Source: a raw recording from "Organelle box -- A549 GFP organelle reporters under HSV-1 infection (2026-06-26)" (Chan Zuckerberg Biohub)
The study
Live human A549 lung adenocarcinoma cells, each well carrying one GFP-tagged organelle marker, are left uninfected or infected with mCherry-tagged herpes simplex virus 1 (HSV-1) at MOI 3 and imaged on a spinning-disk confocal. With this marker there are 9 uninfected and 32 infected fields.

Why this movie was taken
It is one of the uninfected fields, for comparison with the infected wells; nobody chose it for what it shows. Four panels show one field: top left, GFP-tagged NPM1 (nucleolus marker), a maximum projection that may not span the cells' whole depth; top right, label-free phase, one plane; bottom left, the virus's mCherry channel, one plane (no virus was added to this well); bottom right, Hoechst (DNA), one plane. Scale 0.352 µm per pixel. Only 7 frames, at 0, 3, 6, 9, 12, 15 and 18 h after virus was added to the infected wells, so cells can move, divide or detach unseen between frames. Contrast is fixed, fluorescence has gamma 0.7, and the brightest parts can saturate. Bleaching, drift and focus are uncorrected.

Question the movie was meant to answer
Without virus, do the NPM1 signal, the nuclei and the cells' number, shape or position change over 18 h, and if so how?

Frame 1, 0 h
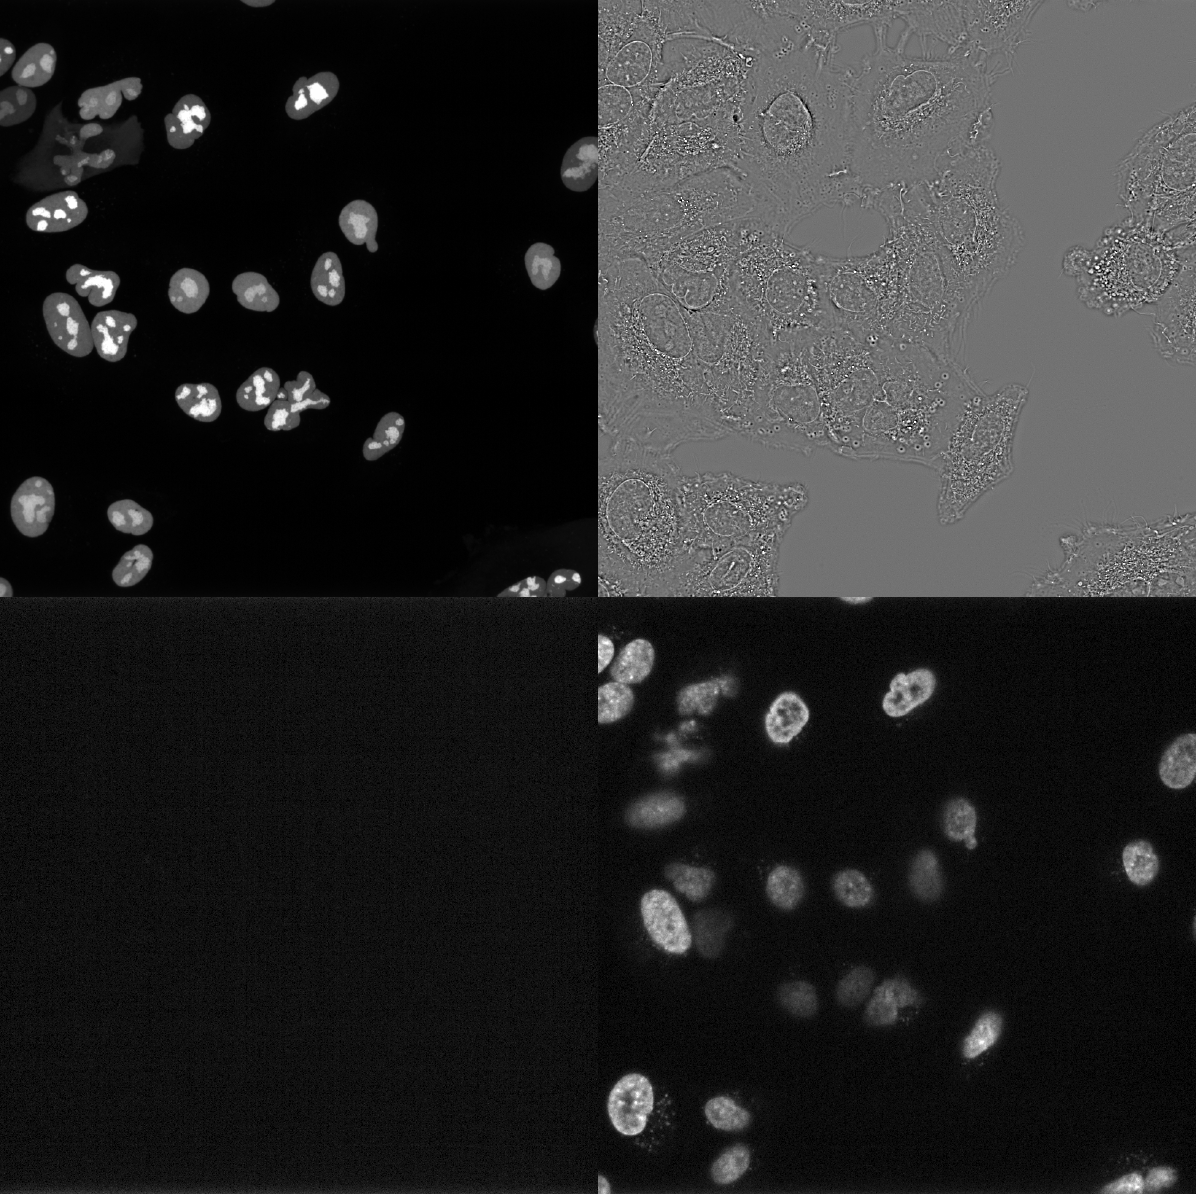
These A549 cells are in interphase and actively making ribosomes, the baseline against which HSV-1's remodelling of the nucleus will be judged. NPM1 is an abundant, mobile protein that, in other work, concentrates in the nucleolus's outer granular component, where ribosomal subunits mature (PMC4786410), while exchanging with a nucleoplasmic pool. Here NPM1-GFP fills one to several irregular, often fused-looking nucleoli per nucleus above a dimmer nucleoplasm, as expected when rRNA synthesis is running. Its level differs widely between cells, probably through unequal expression; some nucleoli saturate, so their brightness cannot be ranked.

The cells form a spread, granular epithelial sheet around a small gap, with ruffled free edges and open substrate over roughly a quarter of the field. About 25 to 30 nuclei are in view, none clearly in mitosis. Several are lobed, one carries a bleb, and in the lower sheet a branched nucleus overlaps another. One near the upper left is broken into connected lobes, with NPM1 also faintly filling its cytoplasm; a flat cell at the lower right edge, with at least two nuclei, shows a weaker haze. That suggests leaky envelopes or recent faulty divisions, so abnormal nuclei exist here without virus. Hoechst dimness in some nuclei partly reflects the single focal plane. The mCherry channel is empty, as it should be.

Over 18 h, the question is whether nucleoli, nuclei and cell number hold steady or drift through growth, division and migration.

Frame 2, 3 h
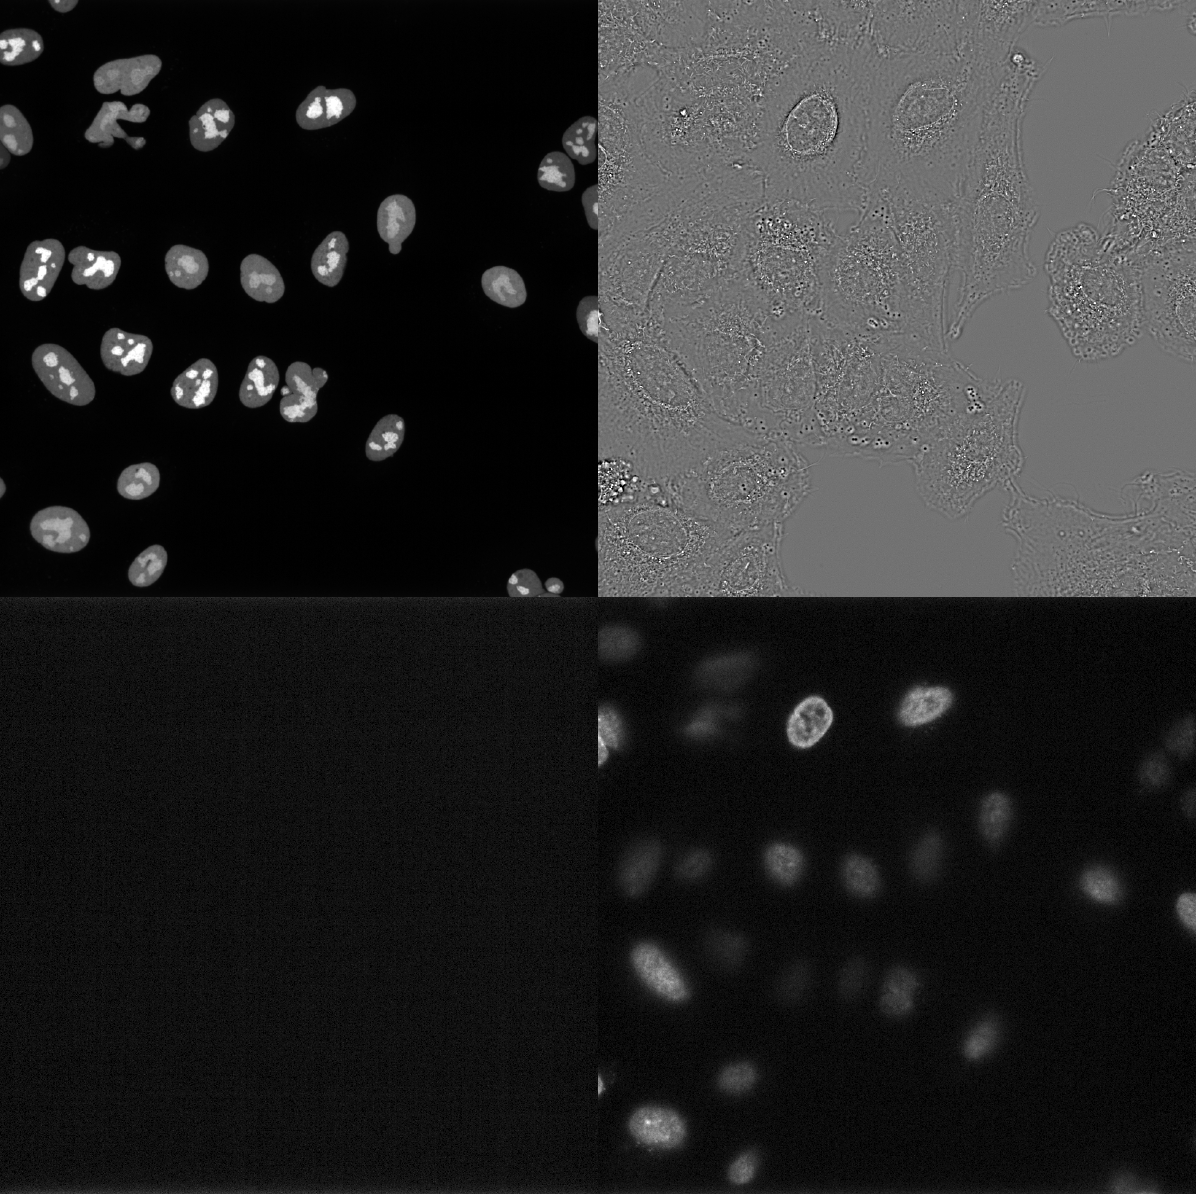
Over these 3 h the epithelial sheet has spread and migrated while ribosome production has probably carried on. The small gap inside it has closed, one cell has stretched along the free edge, and the cells across the open strip have moved closer, with the lower one now touching the sheet by a thin process. Open substrate has shrunk from roughly a quarter to under a fifth of the field. A single interval can't separate crawling from spreading.

Nucleoli persist in every traceable nucleus, often with much the same arrangement, so NPM1 shows no sustained dispersal. Several folded nuclei have smoothed, probably as cells flattened; the bleb persists but is shorter and broader. In the lower sheet the branched nucleus has drawn in its arms, but a bright Hoechst band across it suggests it still overlaps a second nucleus or lobe.

What looks like the fragmented nucleus at upper left is still branched, but its cytoplasmic NPM1 is gone. The multinucleate cell at the lower right edge, which carries a micronucleus, has lost its haze too. That fits envelope repair and re-import, after rupture or a faulty mitosis, if these are the same cells.

About 30 nuclei are now visible, with extra ones at the right edge: immigration or an unseen division. Dimmer, blurred Hoechst is mostly focus.

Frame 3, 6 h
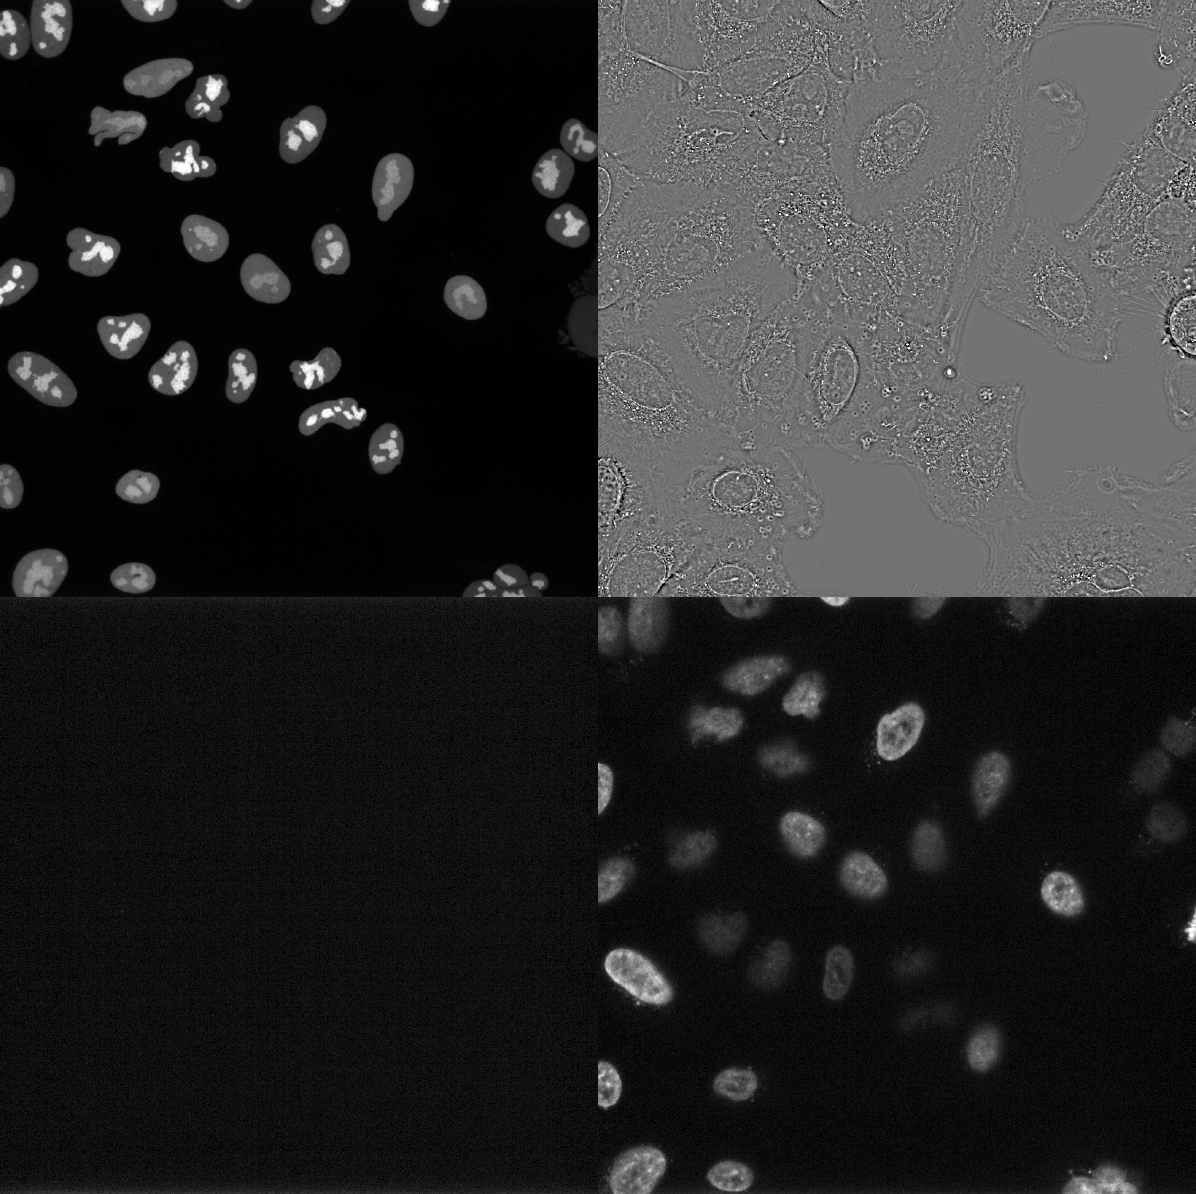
These cells are proliferating: one is in mitosis and another has probably divided since 3 h. At the right edge a cell has rounded up on retraction fibres, its DNA condensed and its NPM1 spread diffusely through the cell. In other work, Cdk1–cyclin B shuts down rRNA transcription at mitosis (PMC4449194) and nucleoli disassemble, so NPM1 dispersal happens here without virus.

In the upper sheet, the round nucleus to the right of the fragmented one, which lay in a compact cell with a thick phase edge, has been replaced by two small lobed nuclei on either side of its place. Their compact, bright nucleoli suggest a recent division with nucleoli already rebuilt, so some lobing may be normal early G1. In the lower sheet, two irregular nuclei now lie apart where the branched nucleus was. Because that object already looked like two overlapping nuclei or lobes, they have more likely separated than been born here, though a division can't be excluded.

Other traceable nuclei keep their nucleoli, and the bleb persists. About 35 nuclei are visible, some having entered at the top. Across the strip, the isolated cell has flattened and now reaches the sheet, narrowing the open substrate.

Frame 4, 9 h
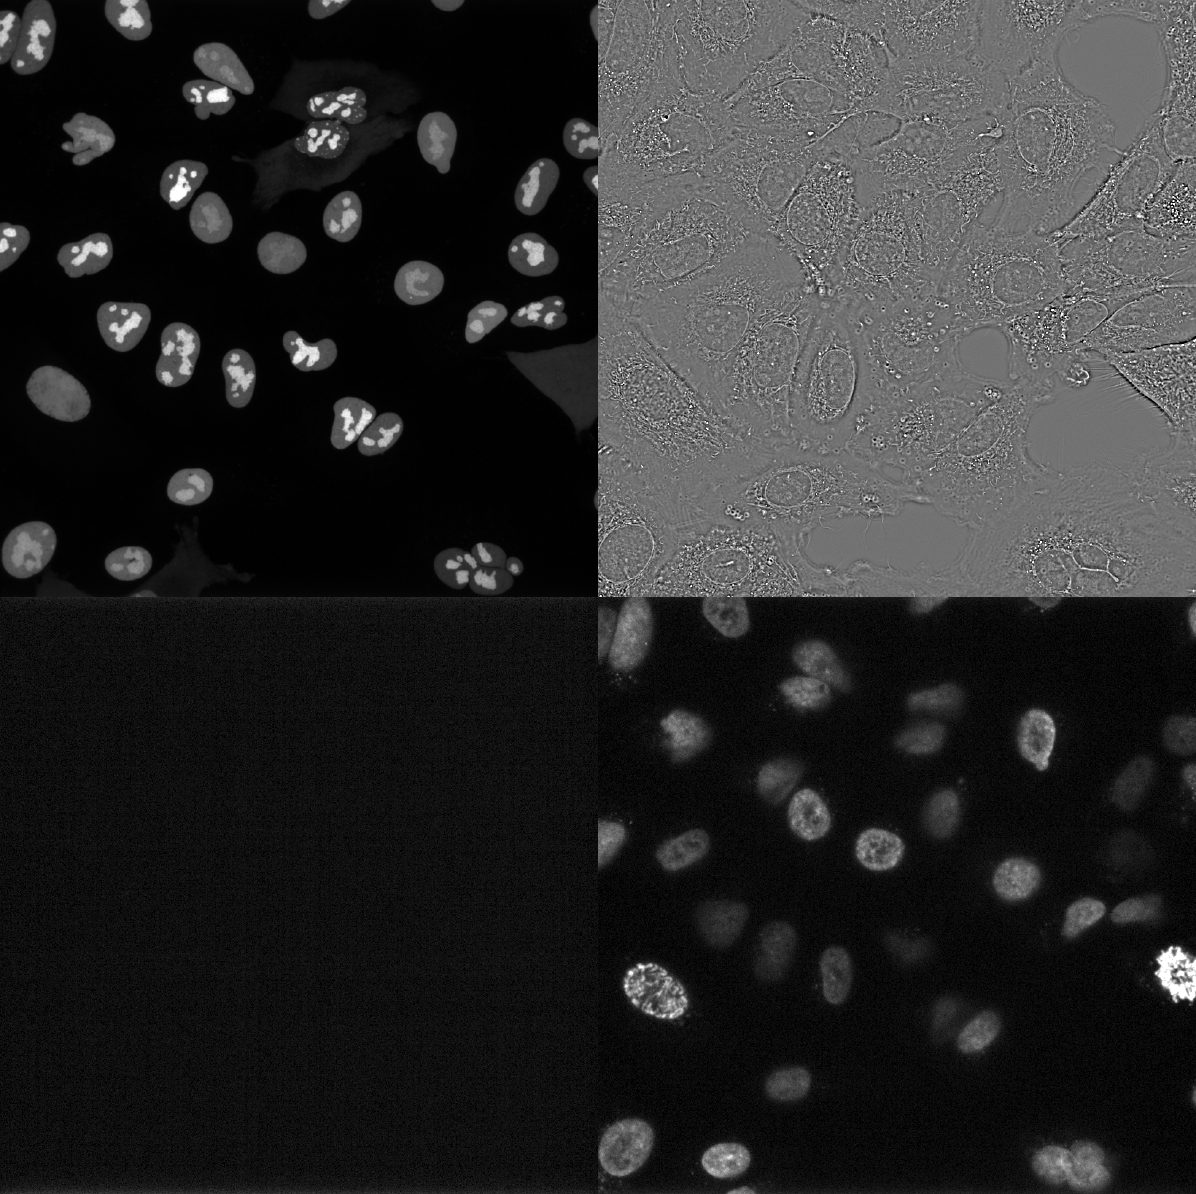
Several cells are passing through mitosis, so NPM1 is now caught at several stages of one cycle. In the left sheet, a large oval nucleus has lost its nucleoli: NPM1 fills it evenly while Hoechst shows clumped, thread-like chromatin. NPM1 still stops at the nuclear edge, so this is probably prophase before envelope breakdown. A nucleus in mid-sheet looks similar but earlier.

At the right edge, a cell with strongly condensed chromosomes has NPM1 throughout its cytoplasm, yet is spread rather than rounded. It may be the mitotic cell from 6 h, delayed. But two small nuclei with nucleoli have newly appeared beside it, either daughters of the 6 h cell or arrivals from outside; their unequal NPM1 levels make sisters less certain.

In the upper sheet, one nucleus has been replaced by a close pair with bright nucleoli, tiny NPM1 foci and cytoplasmic NPM1, as expected of daughters still re-importing it. Similar haze at the bottom suggests another recent division.

The irregular nuclei from 6 h are mostly more compact, whether or not a division made them. The cell at bottom right, now wholly in view, contains abutting nuclei and a micronucleus. It was multinucleate when first seen at the edge, so any division failure came before filming. Spreading cells have split the open strip into smaller gaps, about 5% of the field.

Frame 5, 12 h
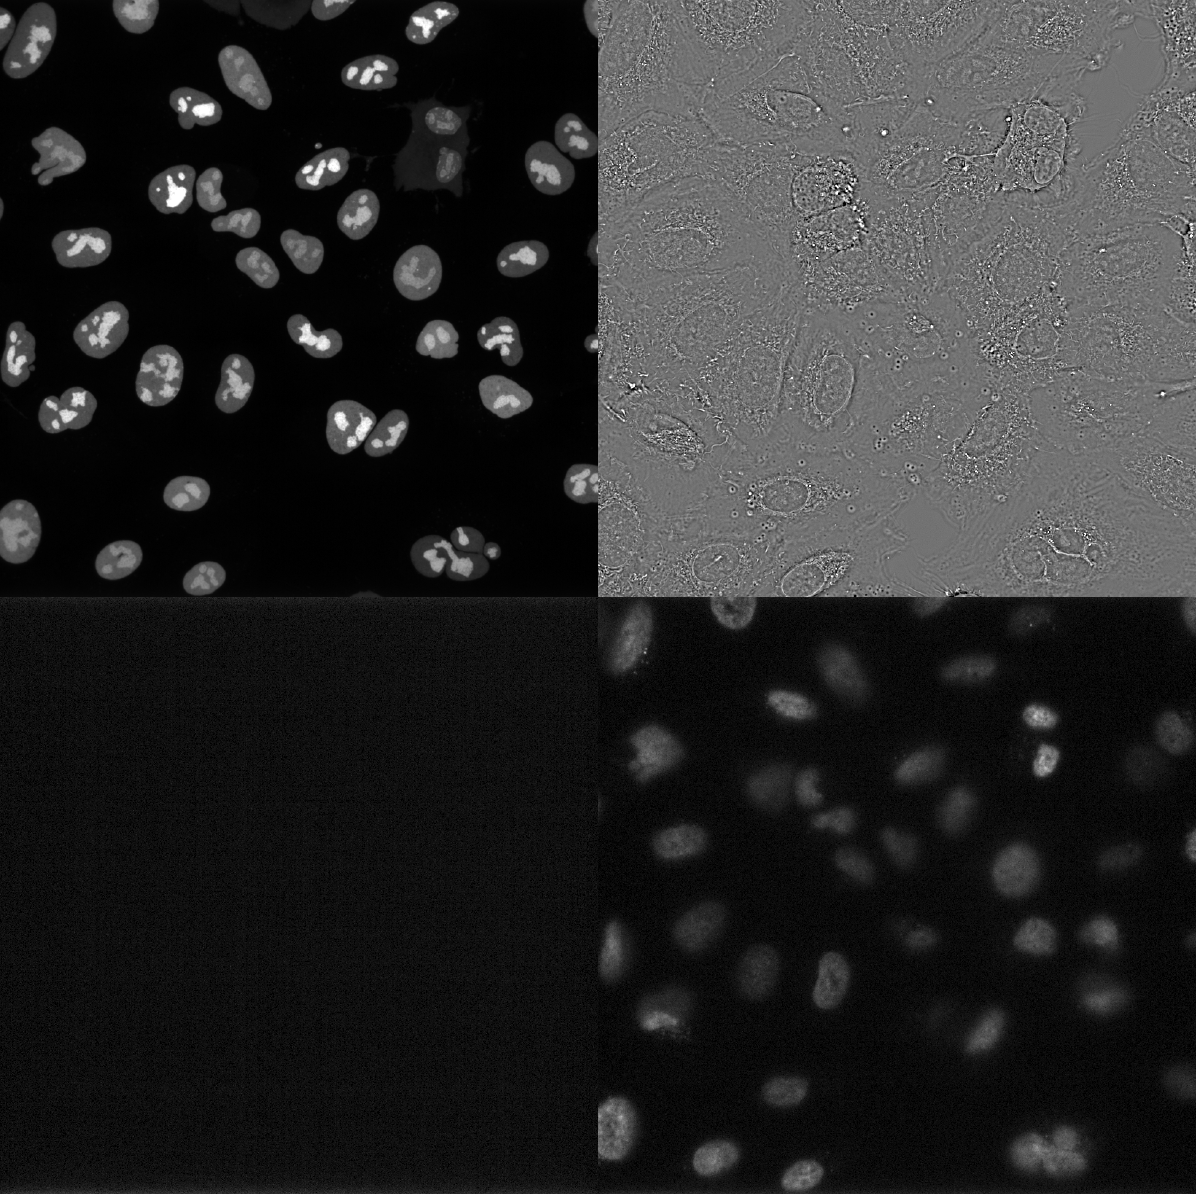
These cells have carried a burst of mitoses through to G1, rebuilding nucleoli as they exit. Where two mid-sheet nuclei were dim and nearly uniform for NPM1, four small nuclei now sit close together, each with modest nucleoli, so both probably divided. The prophase nucleus at left has also gone. Its likeliest daughters are a lobed nucleus at the left edge and a two-lobed one nearby, whose bright nucleoli suggest NPM1 has returned from its dispersed pool; the two lobes could instead be abutting daughters, though together they cover less area than the parent, unlike other pairs here.

The blebbed nucleus is gone; in its place lie two small nuclei with compact DNA, faint nucleolar patches and NPM1 through a shared-looking cytoplasm, as in late telophase or earliest G1. Its clumped Hoechst at 9 h was therefore probably early prophase. At the top edge, two adjoining NPM1-filled cells probably mark another division.

The 9 h daughter pair has separated and cleared its cytoplasmic NPM1 and tiny foci, strengthening the re-import reading. The right-edge mitotic cell is no longer visible, its fate unclear.

About 40 nuclei are now in view, and spreading cells have closed most gaps. The micronucleated cell and the lobed upper-left nucleus persist.

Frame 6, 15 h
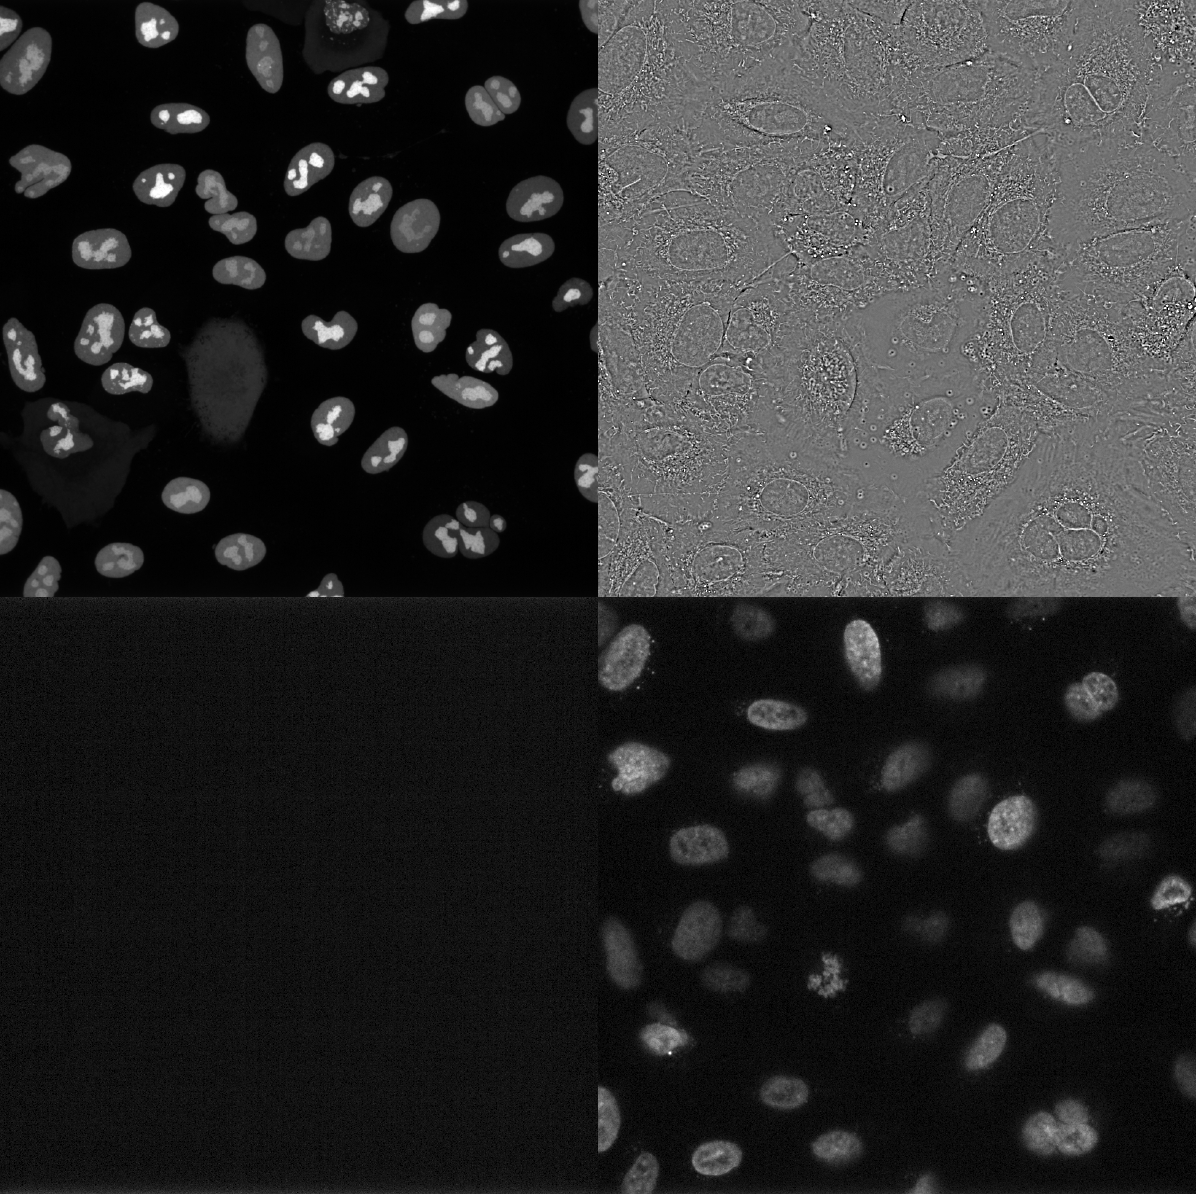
Division continues, with NPM1 moving through its cycle of dispersal and re-import. In mid-sheet, a cell that had nucleoli at 12 h has probably entered prometaphase: its chromosomes are condensed and clustered, and NPM1 fills the whole cell. Beside it, two small nuclei with bright nucleoli have probably replaced one large nucleus, suggesting that division and nucleolar rebuilding fit within 3 h. At the top edge, where NPM1-filled cells already lay at 12 h, a nucleus with speckled NPM1 in an NPM1-filled cytoplasm fits early G1.

The 12 h telophase pair has regained nucleoli and cleared cytoplasmic NPM1, but its nuclei now abut, raising the possibility of failed cytokinesis.

At lower left, NPM1 has spread through the cell holding the two-lobed nucleus of 12 h, whose cytoplasm was clear then. The nucleus keeps its nucleoli while its nucleoplasm has dimmed, so envelope rupture is likelier than ordinary mitosis. The lobed nucleus at the left edge, its probable sister, retains its NPM1, so the leak is confined to one cell. If the two lobes are instead sister nuclei, they share one cytoplasm and cytokinesis failed.

About 45 nuclei are visible, and cells have covered nearly all the remaining open substrate.

